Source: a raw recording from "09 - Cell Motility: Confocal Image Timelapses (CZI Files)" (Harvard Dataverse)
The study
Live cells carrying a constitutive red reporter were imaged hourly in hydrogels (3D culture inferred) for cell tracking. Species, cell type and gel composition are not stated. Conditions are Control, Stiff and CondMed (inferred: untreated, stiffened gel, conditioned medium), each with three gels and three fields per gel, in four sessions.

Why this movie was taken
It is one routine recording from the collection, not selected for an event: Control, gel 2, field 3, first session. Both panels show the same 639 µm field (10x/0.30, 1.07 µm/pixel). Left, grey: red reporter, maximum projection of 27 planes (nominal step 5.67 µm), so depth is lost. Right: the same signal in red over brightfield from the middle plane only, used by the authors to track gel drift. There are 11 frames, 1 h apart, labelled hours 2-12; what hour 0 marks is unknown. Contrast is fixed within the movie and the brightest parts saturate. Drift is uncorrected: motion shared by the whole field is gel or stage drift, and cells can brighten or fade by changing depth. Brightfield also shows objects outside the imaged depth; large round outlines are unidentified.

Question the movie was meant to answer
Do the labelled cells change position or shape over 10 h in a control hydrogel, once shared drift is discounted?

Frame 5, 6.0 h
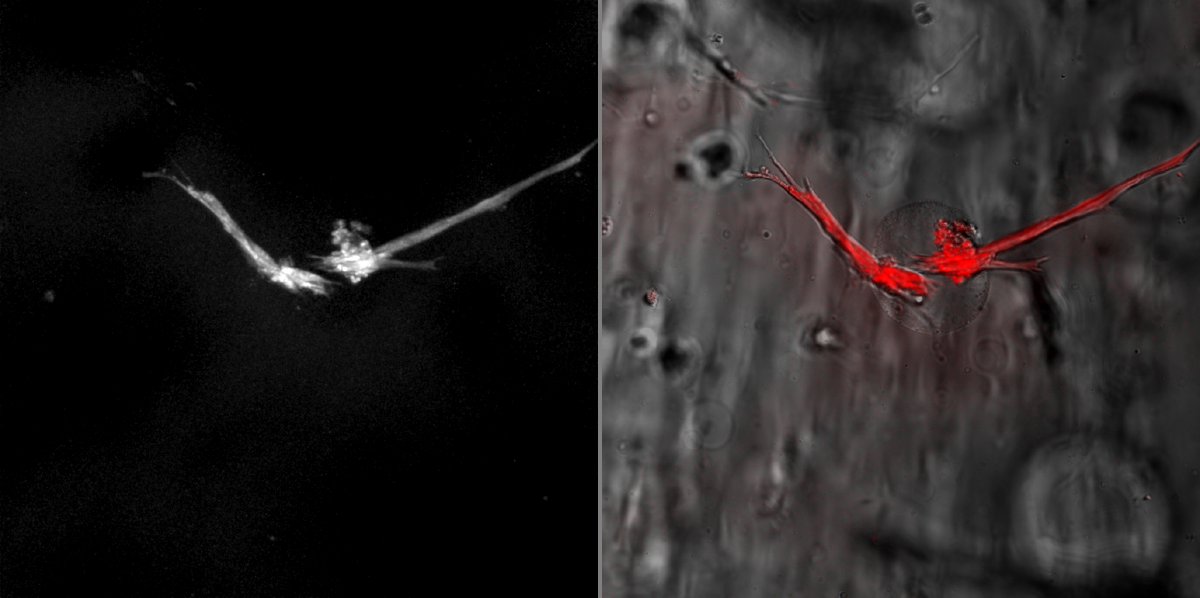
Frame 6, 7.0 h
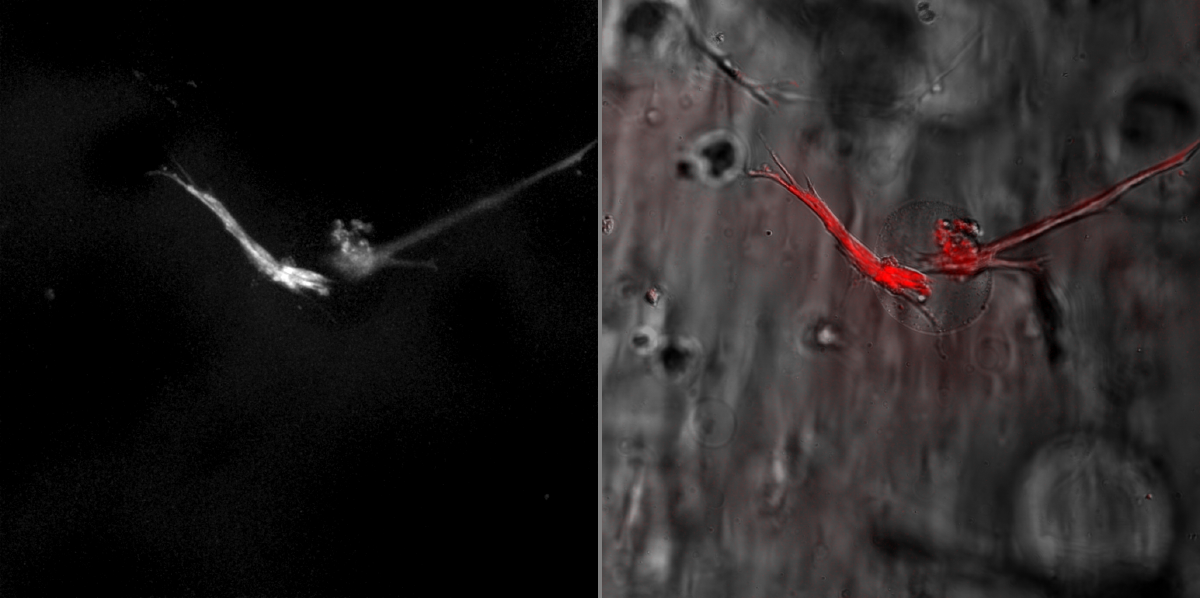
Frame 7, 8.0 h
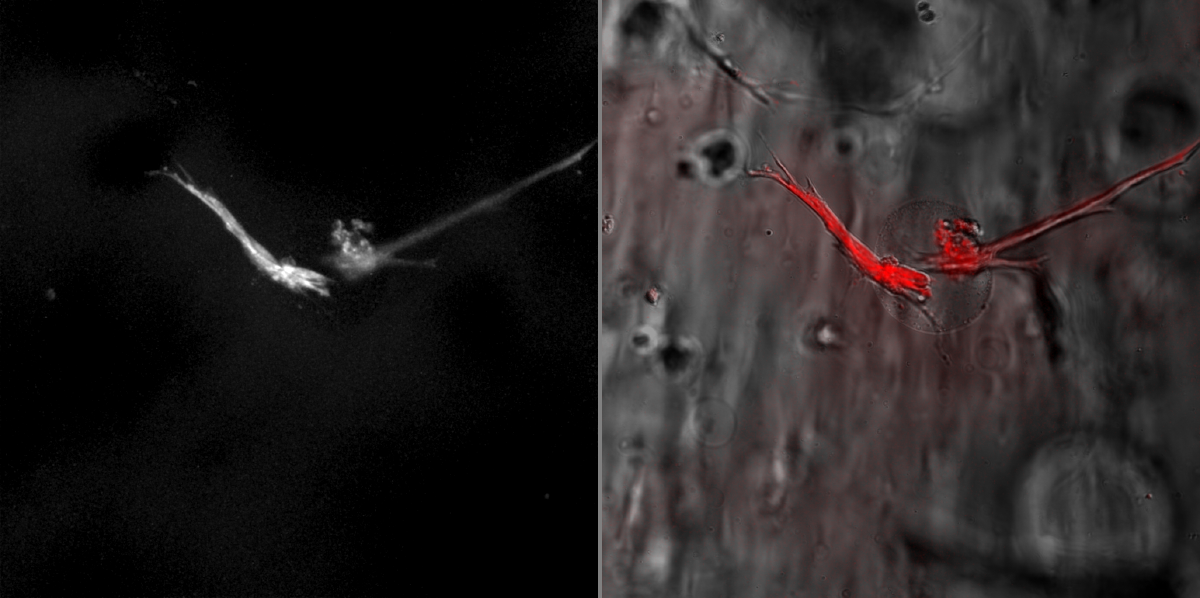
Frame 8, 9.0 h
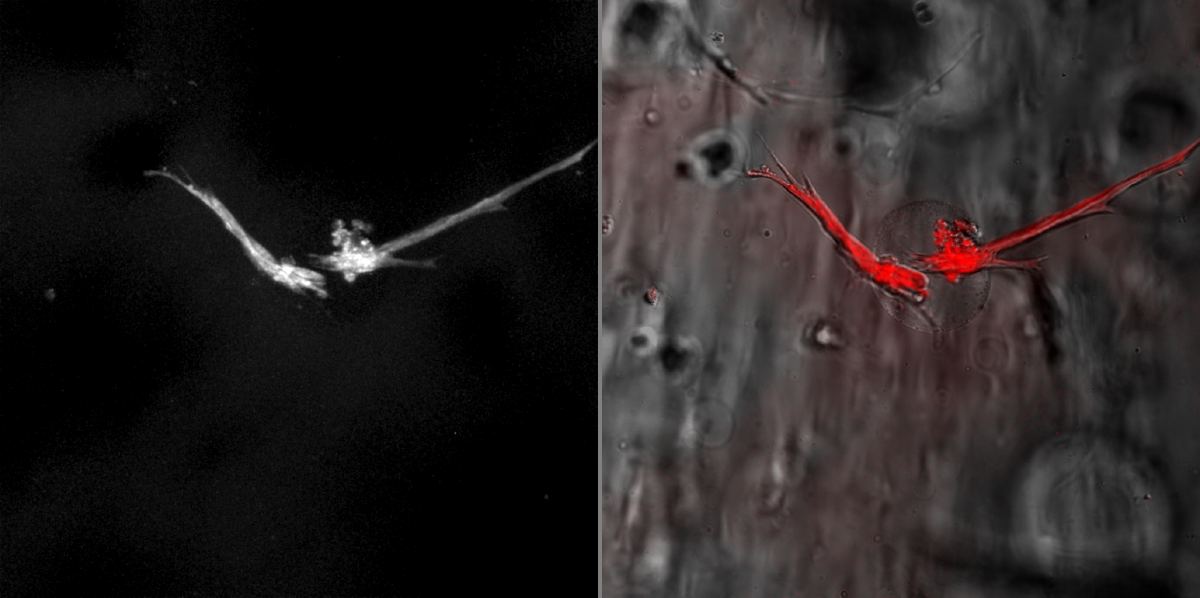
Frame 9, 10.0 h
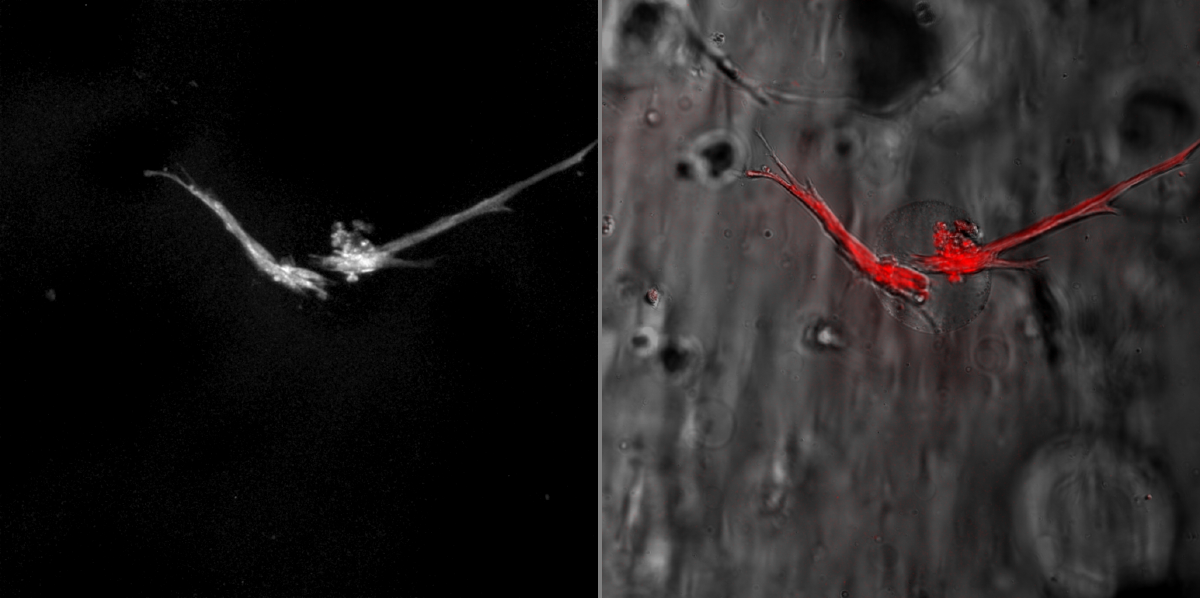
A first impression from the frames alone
Reversible, graded dimming of one cell that a simple focus shift does not easily explain. Seen: at 7-8 h the second body and near shaft turn dim and hazy, the far shaft is less affected, the adjacent clump keeps crisp beads and the first cell stays bright. By 9 h the reporter is back in much the same arrangement. Inference: recovery argues against lysis. A small focus shift also fits poorly, because the projection nominally spans about 150 µm and brightfield from its middle plane shows the cell fairly sharply, so the body should not easily leave the stack. Candidates are a transient obstacle or refracting object in the light path, missing or misplaced planes, an offset between the brightfield and fluorescence planes, or a reversible change in the cell. The sharp boundary between body and clump suggests they lie at different depths or are optically separate.

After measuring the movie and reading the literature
Cell probably dimmed because the focus shifted
One gel-embedded cell seemed to fade for two hours and recover, but the ordinary light image of the whole field changed focus in the same two frames, and one other field shows a similar linked jump, so the fading is most likely a depth or focus effect rather than something the cell did.

What cannot be settled comes first: the individual z planes and stage positions are not available, so the cause of the focus change, its size and any lost planes are untested. The movie is a maximum projection with one brightfield plane, and that reduction could by itself turn a depth offset into apparent fading.

Two elongated cells meet at a round body in a control gel. In 2 of 11 frames, at 7 and 8 h, one cell's body and near shaft fade; by 9 h it looks as before. With display gamma undone, the body falls to 0.34 and 0.41 of its usual signal and returns to 1.00, while the first cell stays at 0.99-1.11. The loss is strongest along the first 130 um of shaft and weakens outwards. Body, near shaft and mid shaft also blur, as light from outside the captured depth would; but the short branch, the far shaft and one shaft segment dim without measurable blur.

The first reader doubted a focus shift because brightfield looked fairly sharp and the stack is nominally ~150 um deep. On the first point, the whole field's brightfield did change: in 58 of 58 cell-free tiles, change into and out of the dim pair exceeds that tile's median, and in 44 of 58 the frames either side match each other better than they match their dim neighbours. A speck 200 um from the dim body sharpens in just those frames.

On the second point, Control gel 1 field 1 shows a step between frames 3 and 4 in which brightfield jumps, a bright body and a thin process appear, and another process turns hazy. This suggests that the projections cover less depth than stated. Across 50 transitions in five movies, 3 of 3 large red jumps fall on the three largest relative brightfield jumps (cyclic-shift p = 0.010). These are two independent episodes in two movies, with thresholds chosen afterwards. Two other brightfield jumps, in a stiff gel, had no red change; the overall correlation is weak (rho 0.27, p 0.06); and in absolute terms this movie's jumps are no larger than routine change in Control gel 1.

I infer that the second cell is tilted in depth, with its body near the edge of the captured range. Another field of the same gel shows no jump at 7-8 h, so the shift appears local to this field. Lost planes remain possible and would also be an acquisition fault; a change in the cell is unlikely (0.03) but not excluded.

The record warns of focus drift and variable depth without mentioning this event; no source paper was found. Focal drift is well known (PMC5943362). Nothing biological is left as new, only a caution to check brightfield focus before reading red changes in these movies as biology.

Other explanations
(a) Lost or mis-indexed planes without real axial motion: about 0.10. Fits selective loss, and a mis-indexed middle plane could also change brightfield; not separable without the planes. (b) Refracting or absorbing object in the light path: about 0.02. None is seen over the cell in brightfield at f6-7, and the brightfield change spans the field; an object outside the frame or far out of focus is not excluded. (c) Reversible loss of reporter in the cell, coinciding by chance with the focus change: about 0.03. Dimming without blur in branch and far shaft is compatible; blur of body and shaft and the whole-field change argue against. (d) The cell moving in depth and back on its own: about 0.03. Compatible with dim plus blur, but does not explain the cell-free brightfield change. (e) Session-wide laser or detector drop: under 0.01. First cell is unchanged, and Control_Gel2_Image1, Control_Gel3_Image3 show no red drop at f6-7. Haze is not uniform evidence: at f6 it dips slightly in Control_Gel1_Image1 (5.1 to 4.5) and Stiff_Gel3_Image2 (2.9 to 2.7), then rises in both.

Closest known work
Nearest opened: PMC5943362 (passages), neural-network focus control in yeast time-lapse; states that thermal drift, uneven surfaces and cell motion in 3D mean no single focal plane serves a whole experiment, and corrects 40 um of focal drift. Same: focal drift in long time-lapse. Differs: yeast in a microfluidic device; does not describe one cell fading from a projection in the passages read. PMC11355451 (opened, passages): offsets from moving the stage between samples; vertical drift was prevented by refocusing. Same: multi-position imaging. Differs: corrects lateral drift. PMC11456528 (search abstract only, not opened): confocal signal loss with depth, static. PMC9980292 (opened with word search, no matches): lung fibroblasts in a 3D hydrogel; not shown to be the source. Left as new: no biology, only a dataset-specific caution.

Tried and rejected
First script failed on an import; rerun as a check. Normalising to the first cell did not remove the dimming (body 0.31, 0.37), so shared dimming is rejected. High-frequency/mean as a sharpness index was uninformative (noise and clump beads dominate). Blur fit on the lower body gave poor fits and no extra blur (r 0.72, 0.80; sigma 1.0, 0.5): it goes against the blur reading but fits badly. Brightfield clump sharpness falls only slightly (0.37 to 0.35). CondMed_Gel1_Image2 was left out of the transition test. Not possible here: depth profiles, stage z, exposure, focus step in micrometres, a comparison of every field imaged at 7-8 h.

